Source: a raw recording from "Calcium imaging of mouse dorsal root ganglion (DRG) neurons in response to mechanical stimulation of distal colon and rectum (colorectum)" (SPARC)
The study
The authors keep the colorectum, spinal nerves and DRGs (T12 to S1) connected ex vivo in warm Krebs solution, stimulate the colorectum mechanically and then chemically, and image one whole ganglion at a time to characterise colorectal afferents and map where they lie.

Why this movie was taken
It is one of many recordings across mice, ganglia and stimuli, not chosen for what it shows. L5 DRG, male mouse, 20.8 weeks, zymosan group. VGLUT2 sensory neurons express GCaMP6f (brighter when calcium rises); only a small share of a ganglion's neurons serve the colon. The stimulus, read from the file name, is probably graded colorectal distension (15 to 60 mmHg); onset times are not recorded. Top: widefield fluorescence, reduced in size. Bottom: same field, aligned, each spot's rise over its baseline relative to its surroundings (black none, white 4%), lightly smoothed; it hides field-wide changes, and movement, focus shifts or debris can light it up. Rings or crescents there are probably dust. 175 frames, 0 to about 35 s (timed from this mouse's other recordings), one kept in 12, so brief events can be missed. Scale not recorded.

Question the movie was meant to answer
Do any neurons in this ganglion change their calcium signal during the stimulus, and if so, which, when and where?

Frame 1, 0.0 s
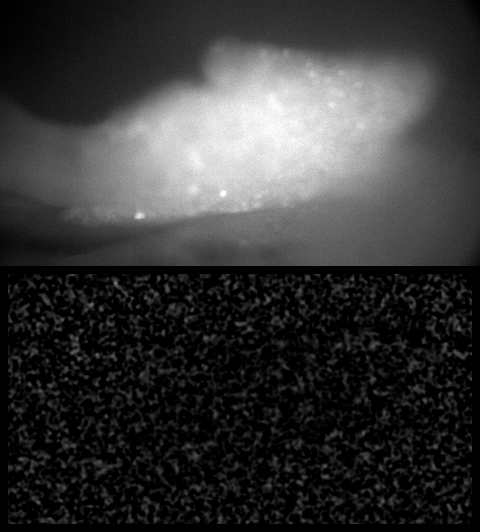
The L5 ganglion holds the cell bodies of sensory neurons whose single axon splits, one branch running out through the spinal nerve to peripheral tissue and the other into the spinal cord. VGLUT2 neurons, the glutamatergic majority, carry GCaMP6f. Stretching the colorectal wall should open mechanically gated channels in the colonic endings; if spikes reach the soma, voltage-gated calcium channels open and GCaMP6f brightens within a fraction of a second, then fades more slowly as calcium is pumped out. Most L5 neurons serve the hindlimb and skin, so distension should recruit few cells, if any. Zymosan inflames the colon and, in other work, sensitises its afferents, though one recording cannot test that.

For now the ganglion appears quiet. Its body glows diffusely as out-of-focus light from many labelled neurons blends together, and it narrows at one end into a dimmer trunk, probably nerve or root. Single somata stand out mainly along the margins: two very bright ones on the lower edge and a scatter near the end away from the trunk. Their steady brightness could mean high GCaMP expression, raised resting calcium or injured cells, and does not itself show firing. The rise map holds only fine noise, with no soma-sized spot above baseline.

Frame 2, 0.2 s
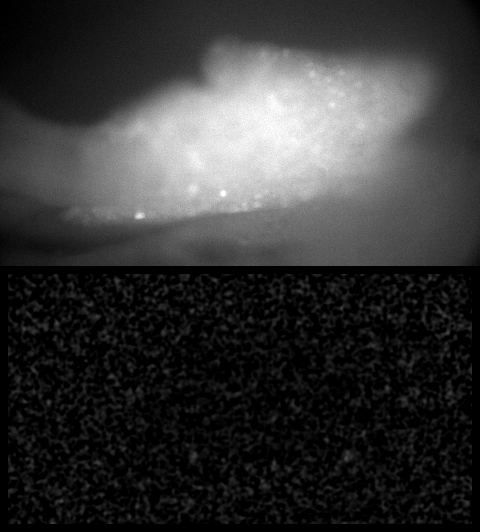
The ganglion may already contain one weakly active neuron, though a single step above baseline cannot establish it. Two faint soma-sized patches appear. One coincides with a blurred, already bright soma just inside the lower margin, beside one of the two very bright cells. The other lies on the ganglion's dim lower flank, toward the end away from the trunk, over a cell too blurred to resolve.

The second is the more interesting. Its local fluorescence has gone up by about 3% since the first frame, a step that a few spikes could cause by letting calcium in through voltage-gated channels. The blurred soma was just as bright at the start, so it has not visibly changed, and a slightly high baseline or slow focus drift explains it without any spike. A real transient in the flank cell should stay at one site and fade within about half a second, because GCaMP6f follows separate spikes up to about 4 Hz in this kind of ganglion (PMC6513768). The other labelled neurons show no distinct rise, consistent with distension not yet having begun or with colonic afferents being rare in L5.

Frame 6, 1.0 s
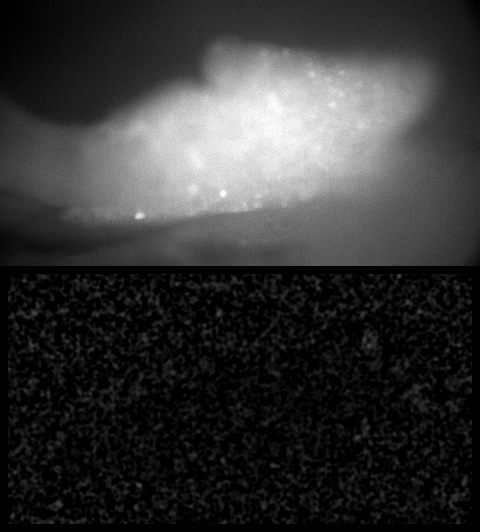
A neuron on the ganglion's lower flank may have fired one small burst and cleared its calcium. Its patch is strongest at 0.4 s, about 2% above its local baseline, much weaker at 0.6 s and gone by 0.8 s. So quick a loss does not rule out a cell, since GCaMP6f resolves separate spikes up to about 4 Hz in this kind of ganglion (PMC6513768), but one such event could still be noise or debris. The blurred soma inside the lower margin never strengthens, so its faint patch is not a transient.

A new faint patch now lies beside the cluster of somata at the end away from the trunk, and a weaker one lies near the lower border of that end. Both emerge only around 0.8 s, and neither coincides clearly with a resolved cell body. The ganglion does not shift measurably as they appear, so shared sideways movement is not the cause. An out-of-focus neuron or debris drifting overhead remains possible for each. If distension has begun, it has recruited no group of neurons here.

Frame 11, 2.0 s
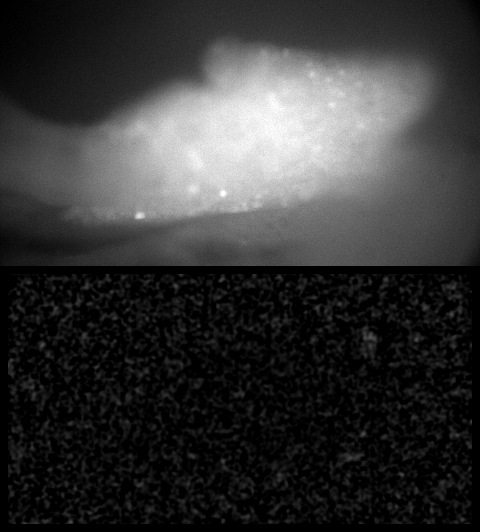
The neuron on the ganglion's lower flank has probably fired a second time, and two other sites are also brighter. Its patch returns at 1.8 s at the same place as at 0.2 to 0.4 s, about 2.5% above its local baseline after more than a second of quiet, and is already weaker at 2.0 s. A sharp rise that fades at a fixed site suits GCaMP6f reporting a few spikes better than movement, since the ganglion stays still.

A much smaller spot inside the ganglion, toward the end away from the trunk, appears at 1.2 s, is clearest at 1.4 to 1.6 s and fades by 2.0 s. It could be a small neuron firing once or twice, although no cell body is resolved beneath it.

The patch beside the cluster of somata stays in place for the whole second, which weakens the idea of something drifting overhead. It is brightest around 1.4 to 1.6 s, then stretches out and remains weak. A neuron out of focus could sustain such a rise during distension, but its changing outline leaves a local focus change possible.

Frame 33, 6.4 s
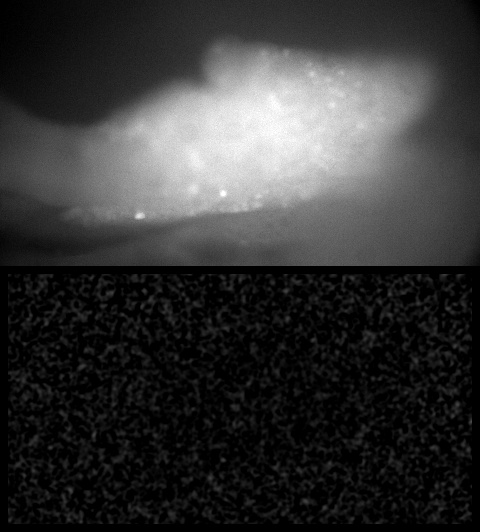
The neuron on the ganglion's lower flank has probably fired two more times and then fallen silent. Its patch returns at 3.8 to 4.0 s and again, a little stronger, at 4.8 to 5.2 s, about 2% above its local baseline each time. It lies where the 0.4 and 1.8 s rises did and fades by 5.6 s. Four brief rises at one site, unevenly spaced, while the tissue holds still, are hard to explain by debris or movement and suit sparse spiking.

A second neuron may have kept its calcium slightly raised for several seconds. The patch beside the cluster of somata holds at about 1.3% through 5.6 s and is weak by 6.4 s, with no matching change in the sharp somata nearby. From 3.8 to 4.4 s it forms a ring with a darker centre, as expected of a soma whose GCaMP6f fills the cytosol but largely spares the nucleus. Low-rate firing could hold it up this long, since a single spike's signal would fade sooner. A slowly adapting colonic afferent would fit, but without the distension time this is a guess, and a local focus change remains possible.

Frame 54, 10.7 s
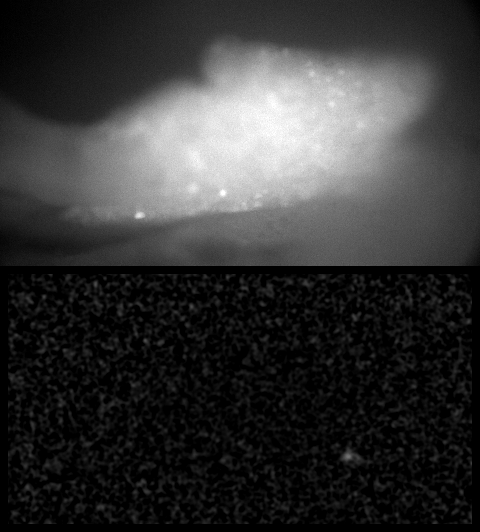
The neuron on the ganglion's lower flank has probably fired again after more than four silent seconds. Its site stays at baseline from 5.6 to 9.7 s, brightens slightly around 9.9 s and carries a compact patch with a bright core and a ragged skirt by 10.5 to 10.7 s, about 3% above its local baseline and its clearest rise so far. That onset is fast enough for spikes to open voltage-gated calcium channels and load GCaMP6f. It is the site of the four earlier brief rises, so the same cell is probably active intermittently. Its body is blurred and at the ganglion's dim edge, but debris would have to return repeatedly to one place.

The suspected second neuron beside the somata cluster stays weakly raised, by a little under 1%, from about 7.6 to 9.8 s and is lost by 10.1 s. Its rise has therefore lasted some eight seconds, sinking gradually rather than switching off. Slowly declining firing would give this, and so would slow local focus drift. No group of neurons responds together.

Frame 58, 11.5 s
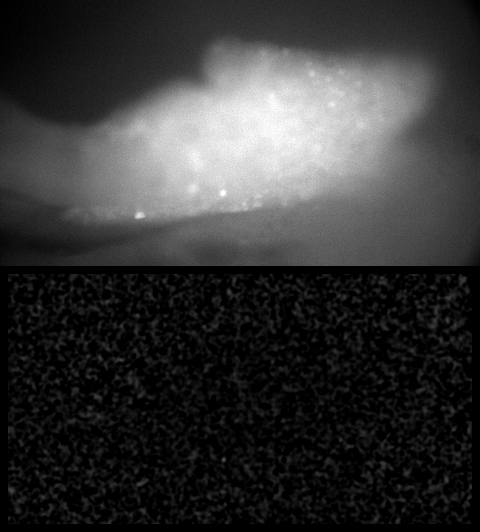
The neuron on the ganglion's lower flank has probably cleared the calcium from its last burst, and the ganglion is again without a detectable response. The patch is weaker but at the same site at 10.9 s and lost in the noise by 11.1 to 11.3 s, having halved within about 0.2 s of its peak. That is quick but within reach of GCaMP6f, which in this kind of ganglion resolves separate spikes up to about 4 Hz (PMC6513768), and it fits a small calcium load that buffers and pumps remove soon after firing stops. The ganglion does not shift measurably during the rise or the fade, so edge movement is the weaker explanation.

The two very bright marginal somata show tiny, simultaneous specks of rise at 11.3 and 11.5 s. Slight tissue shift could produce these, as it would at any sharp, bright cell. A faint spot at the upper margin near the somata cluster, at 11.1 to 11.3 s, is too close to noise to call. The suspected second neuron remains undetectable.

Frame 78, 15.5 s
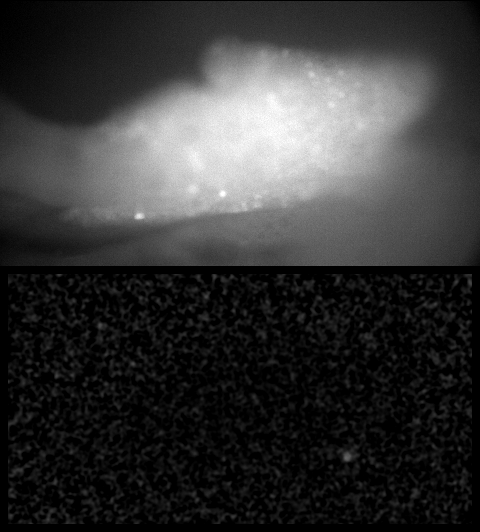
The neuron on the ganglion's lower flank, toward the end away from the trunk, has probably fired again after about four quiet seconds. No distinct rise is seen there through 15.1 s, but by 15.5 s a compact, soma-sized core with a faint halo stands clearly above the noise. That onset, within about 0.4 s, suits GCaMP6f reporting calcium entry during a short spike burst, and the halo would fit light scattered from a cell slightly out of focus.

It lies at the site of the 10.7 s patch and of the earlier brief rises. The very bright soma on the lower margin flickered at 13.5 s with no rise here, and shows none now. The ganglion did shift very slightly at about 14.7 s, but this site stayed dark for half a second afterwards, which argues against a shared tissue shift.

No other neuron clearly responds; the suspected one beside the somata cluster shows at most a hint. Sparse firing could be distension-evoked or spontaneous; the stimulus timing is unknown.

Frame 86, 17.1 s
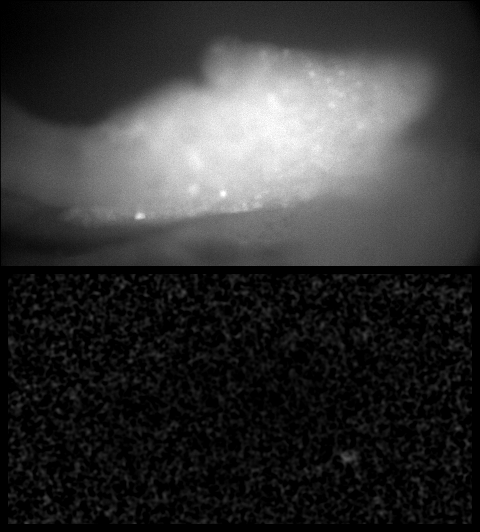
The neuron on the ganglion's lower flank is very probably firing in short, separate bursts. Its signal strengthens from 15.5 to 15.7 s, reaching about 4.5% above its local baseline, is weak by 16.1 s and lost in noise at 16.3 and 16.5 s, then returns by 16.9 s and is already fading at 17.1 s. Each burst would let calcium in through voltage-gated channels, and extrusion and buffering would lower it again between bursts.

The return to one site with similar size strengthens the case for a cell over passing debris, and the larger event has the lopsided shape of a calcium transient, jumping within one 0.2 s step and then taking about half a second to fade. The ganglion shifts slightly around 16.7 to 17.1 s, yet the sharp marginal somata show no matching rise, so shared sideways movement is an unlikely cause.

The suspected second neuron beside the somata cluster is again raised by about half a percent, too faint to call a response. Clear activity is still limited to one cell, and whether distension drives it remains unknown.

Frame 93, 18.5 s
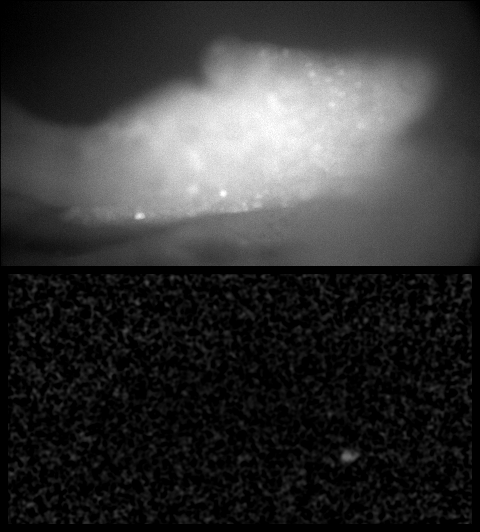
The neuron on the ganglion's lower flank has probably fired two more bursts in quick succession. Its last signal sinks into noise by 17.3 to 17.5 s and is absent at 17.7 s. At 17.9 s the same site jumps to about 3% above its local baseline, sags through 18.1 to 18.3 s, then jumps to about 3% again at 18.5 s. A second burst arriving before the first has cleared would keep the soma raised like this, so calcium does not return to rest between them.

The rises since 15.5 s peak about 1.2, 1.0 and 0.6 s apart. Shortening gaps suit a cell firing more often better than a regular pulse of the bath or tissue.

A much smaller spot deeper inside the ganglion appears at 18.1 to 18.3 s and is nearly gone by 18.5 s. It lies at the site of the brief spot seen at 1.4 s and has the same small size, so a second, small neuron may be firing rarely. It rises with a burst in the flank cell only by chance, as far as this movie can tell, and two brief events do not amount to recruitment.

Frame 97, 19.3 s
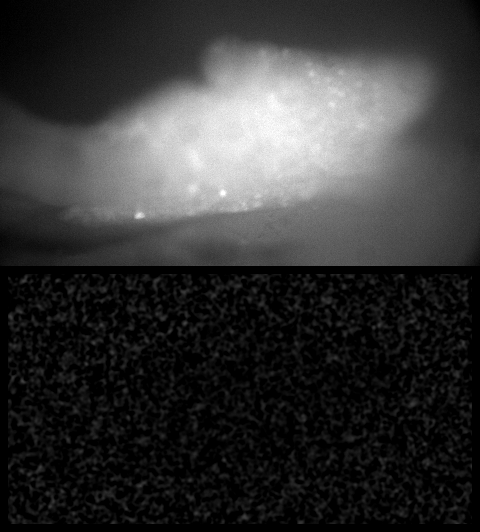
The neuron on the ganglion's lower flank has probably stopped firing for now, and its calcium is returning to baseline. Its signal stays strong through 18.7 s, weakens and spreads slightly by 18.9 s, is barely traceable at 19.1 s and is lost by 19.3 s. A fade over about half a second would fit pumps and buffers clearing a small calcium load, with GCaMP6f releasing its calcium.

The event as a whole looks about as long in its rise as in its fall, but the raised period was built from two abrupt steps, at 17.9 and 18.5 s, followed by this slower loss. Spikes arriving in two clusters explain that shape better than tissue moving gently in and out of focus. The ganglion shifts very slightly at about 19.1 s, when the signal has already mostly gone, so the shift did not start the fade.

The small spot deeper inside does not return, and no other neuron joins, so nothing suggests wider recruitment.

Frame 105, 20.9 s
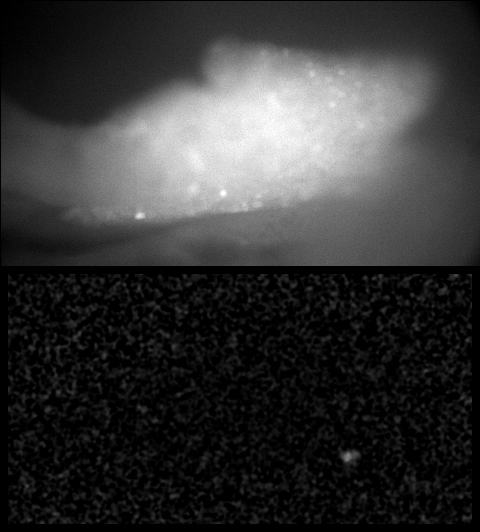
The neuron on the ganglion's lower flank is probably active again, with calcium building up and then holding. Its site is quiet through 19.9 s, faint at 20.1 s and clear by 20.3 s at about 3% above its local baseline, holds near that level, and rises a little further by 20.9 s. Repeated spikes could do this: each lets in more calcium until entry roughly balances extrusion, keeping GCaMP6f bright.

The onset takes about 0.4 s, slower than the one-step rises at 17.9 and 18.5 s, as it would if spikes were spread out instead of bunched. The very bright soma on the lower margin also shows a tiny speck just before and as this rise begins, and the ganglion shifts by a fraction of a soma's width at 20.9 s. A shift at the end cannot explain a plateau that began 0.6 s earlier, though it could have sharpened the last increase. Against a regular bath pulse, this onset comes nearly 2 s after the last, longer than the earlier gaps.

No other neuron responds detectably. One active cell without a known distension time cannot be called a colonic afferent.

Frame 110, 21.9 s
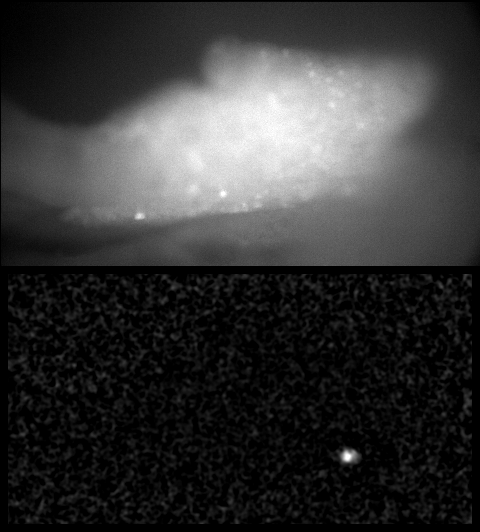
The candidate neuron at the ganglion's lower border is now probably firing harder, giving its strongest calcium signal so far. The plateau I described sags slightly at 21.1 to 21.3 s, then the same site climbs at each step from 21.5 to 21.9 s, when its core nears the top of the 4% scale. The new climb starts from an already raised level, as expected if spikes arrive faster than pumps and buffers can clear calcium, so each transient adds to the last. The compact core with a dimmer flank would fit one soma slightly out of focus, though a second, adjacent cell is possible.

The much brighter marginal somata show no matching rise, though shared movement or refocusing should affect them too. This strengthens the case for firing, although local tissue movement is not excluded. No other neuron joins in. Increasing distension could drive such a build-up, but with the stimulus time unknown, that is a guess.

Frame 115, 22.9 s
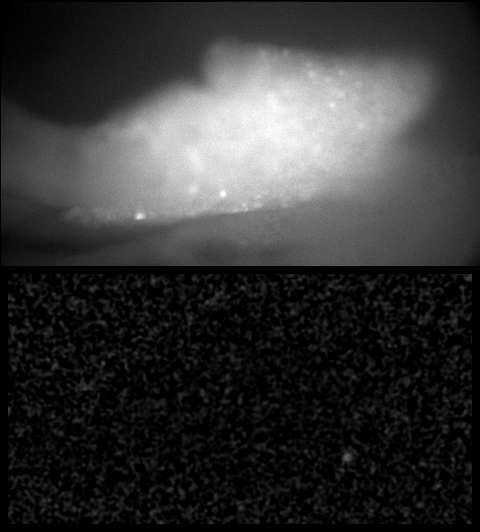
The neuron on the ganglion's lower flank has probably stopped firing or slowed sharply, and is now clearing the calcium from its strongest burst. Its signal is still near peak at 22.1 s, then weakens at each step from 22.3 s and is only faintly above noise at 22.9 s. With few new spikes opening calcium channels, pumps and buffers would draw calcium down and GCaMP6f would dim smoothly, as here.

The final climb took about 0.4 s and ended in its largest single step, whereas the signal needs about 0.7 s to fall by half and has still not quite reached baseline. That asymmetry, a fast rise and a slower decay, matches the shape of the 15.7 s event and favours a calcium transient over focus movement. The fade is also slower than after the smaller bursts, as expected of a larger calcium load. The core and its dimmer flank fade together without shifting, so one blurred soma is likelier than two independently firing cells.

No other neuron responds detectably, so the clear activity remains confined to this one cell.

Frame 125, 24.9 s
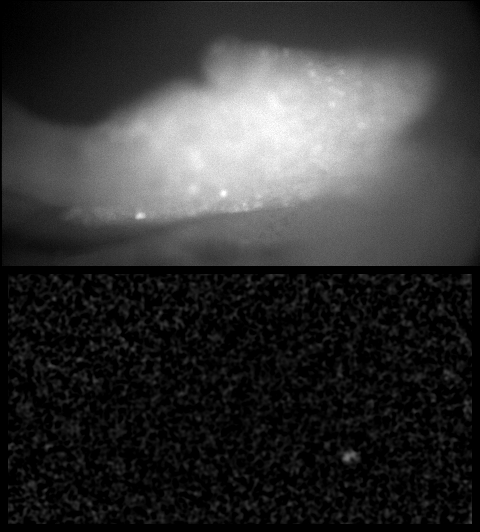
The neuron on the ganglion's lower flank has probably cleared its calcium and fired again. Its last signal is very faint by 23.3 s and gone by 23.5 s, so its fade took about 1.5 s from the peak, as expected when pumps and buffers empty a heavily loaded soma. It stays quiet through 23.9 s, jumps to about 3% above its local baseline at 24.1 s, sags by 24.7 s and is up again by 24.9 s. A second burst arriving before the first clears would give that pattern.

The signal now looks broader and almost two-lobed, extending over its dimmer flank. Core and flank rise together, as they did in the earlier bursts, so one soma with unevenly bright cytosol explains the outline more simply than a newly active neighbour. At this low level noise can also break up a blurred cell's outline. By 24.9 s the ganglion has moved slightly against the camera, and faint streaks beyond its far end are probably dust unmasked by that shift; the jump at 24.1 s came from a quiet baseline at the same site.

No other neuron responds convincingly.

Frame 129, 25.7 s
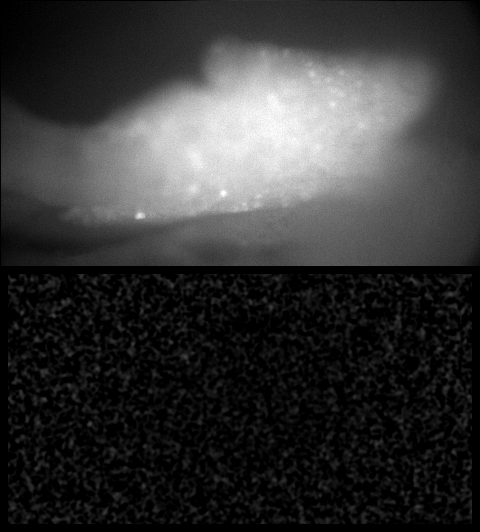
The neuron on the ganglion's lower flank has probably stopped firing again and is clearing its calcium. Its signal holds through 25.1 s, drops sharply by 25.3 s, is barely traceable at 25.5 s and is lost in noise by 25.7 s. This 0.6 s fade is well under half as long as the one after its strongest burst, as expected if this weaker burst left less calcium for pumps and buffers to remove.

The outline at 25.1 s is arched around a dark notch. A neuron can look like this on its own, because GCaMP6f fills the cytosol and largely spares the nucleus, so a soma with an off-centre nucleus shows a bright patch and a partial ring. Both parts fade together, which fits one cell better than two neighbours firing independently, although dust lying across a blurred cell could also cut such a notch. The streaks beyond the ganglion's far end largely vanish by 25.1 s while this signal stays bright, so a shift is unlikely to explain the rise.

No other neuron responds detectably.

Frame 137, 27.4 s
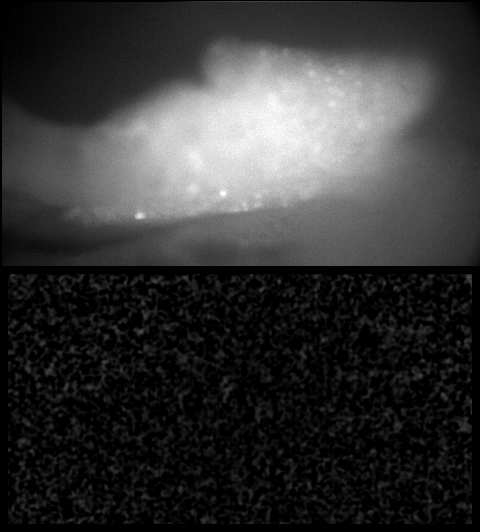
The neuron on the ganglion's lower flank has probably fired one more short, weak burst and cleared its calcium again. Its site is quiet at 25.9 and 26.1 s, clearly raised by 26.4 s at about 3% above its local baseline, still raised at 26.6 s, weaker at 26.8 s and nearly lost by 27.2 s. A rise within a single 0.2 s step followed by nearly a second of decline is the shape GCaMP6f gives to a few spikes letting in a small calcium load, well below the strongest burst at 21.9 s.

The outline is a single compact core, in the same place as before. The rises since 15.5 s are unevenly spaced, which argues against a regular pulse of the bath. The ganglion shifts slightly at about 25.9 s and again by 27.4 s. The first shift left the site at baseline for two steps and the second came after the rise, so neither started the signal, though the second could have hastened the end of the fade.

Faint patches near and beyond the far end accompany the later shift, so they are probably movement. No other neuron responds detectably.

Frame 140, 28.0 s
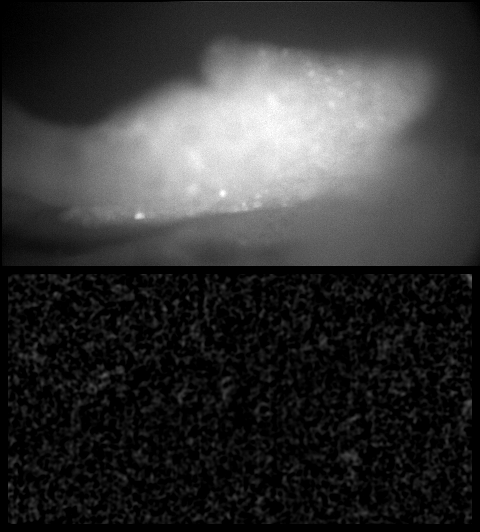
The neuron on the ganglion's lower flank has stayed near resting calcium and may just be starting another burst. Its site shows nothing distinct at 27.6 and 27.8 s, then a faint, soma-sized patch at 28.0 s, about 2% above its local baseline. A one-step rise at this site is how its earlier bursts began, so first calcium entry is a fair reading, though it is far below the 21.9 s peak.

It has company: a streak lies deeper in the ganglion, and an elongated patch has formed where the trunk meets the ganglion. Several marginal somata also look sharper at 28.0 s, and the ganglion has been shifting slightly, so tissue or focus movement explains those scattered, elongated shapes better than neurons firing together.

A crescent inside the ganglion persists through the interval and is probably dust rather than a cell. If the border patch strengthens at its site while the others fade, firing becomes likelier still. So far no new neuron is convincingly recruited.

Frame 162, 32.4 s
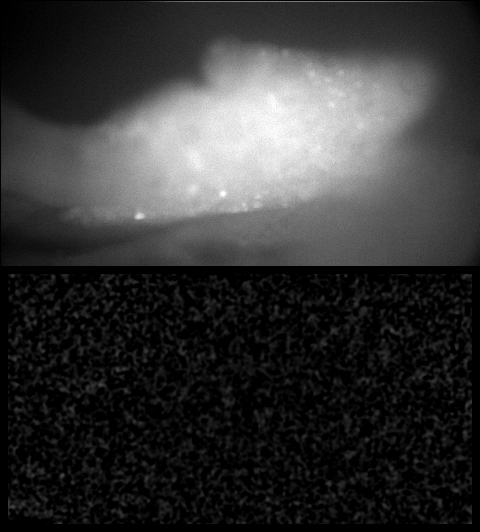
The neuron on the ganglion's lower flank has probably fired its most sustained run of bursts since 21.9 s, and is now near resting calcium again. The faint patch of 28.0 s strengthens at its site by 28.2 s while the patch at the trunk fades, and again at 28.8 s. A much larger rise then climbs from 29.4 s to about 6% above its local baseline at 29.8 s, second only to the 21.9 s peak. Calcium falls nearly to rest by 30.8 s, jumps again by 31.2 s and peaks near 5% at 31.6 s. Each steep climb is followed by a fade of about 0.6 to 1 s, as expected when spikes bunch and pumps then clear the load.

By 32.4 s the signal is almost gone. The dust crescents have also disappeared by then, after a shift of the ganglion, but they were present at 31.0 s when the signal was low, so the two do not follow each other. The thin curved streak beside the cell is probably one of these crescents.

The tiny inner spot of 1.4 and 18.1 s flashes a third time at 29.0 to 29.2 s, so a second neuron that fires rarely is possible. No other neuron responds convincingly.

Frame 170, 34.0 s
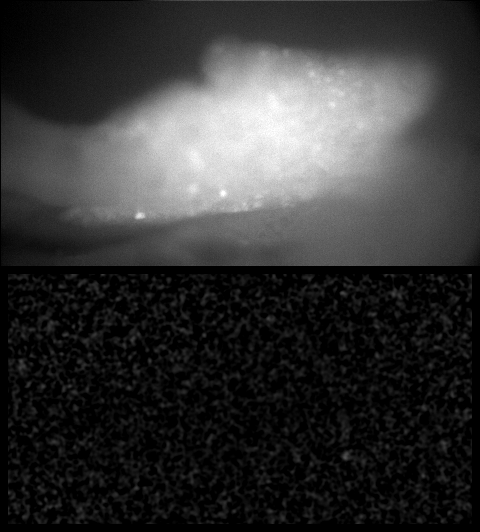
The neuron on the ganglion's lower flank has probably fired another short, weak burst after about a second near resting calcium. Its site shows nothing distinct from 32.6 through 33.4 s, jumps to about 3% above its local baseline at 33.6 s, still carries a compact, soma-sized core at 33.8 s and is dimmer at 34.0 s. An onset within one 0.2 s step followed by a slower decline fits a few spikes letting in a small calcium load, well below the 21.9 s peak.

The patch returns without the dust crescents that accompanied the earlier bursts, so the two come and go independently, and the loss at 32.4 s is best read as cleared calcium. The lower marginal somata look smeared at 34.0 s, and the ganglion is drifting slowly, but a slow drift would not produce a rise this abrupt at one site only.

No other neuron responds convincingly. Near the recording's end, the evidence supports one intermittently active cell and no recruited group, and its link to distension remains unknown.

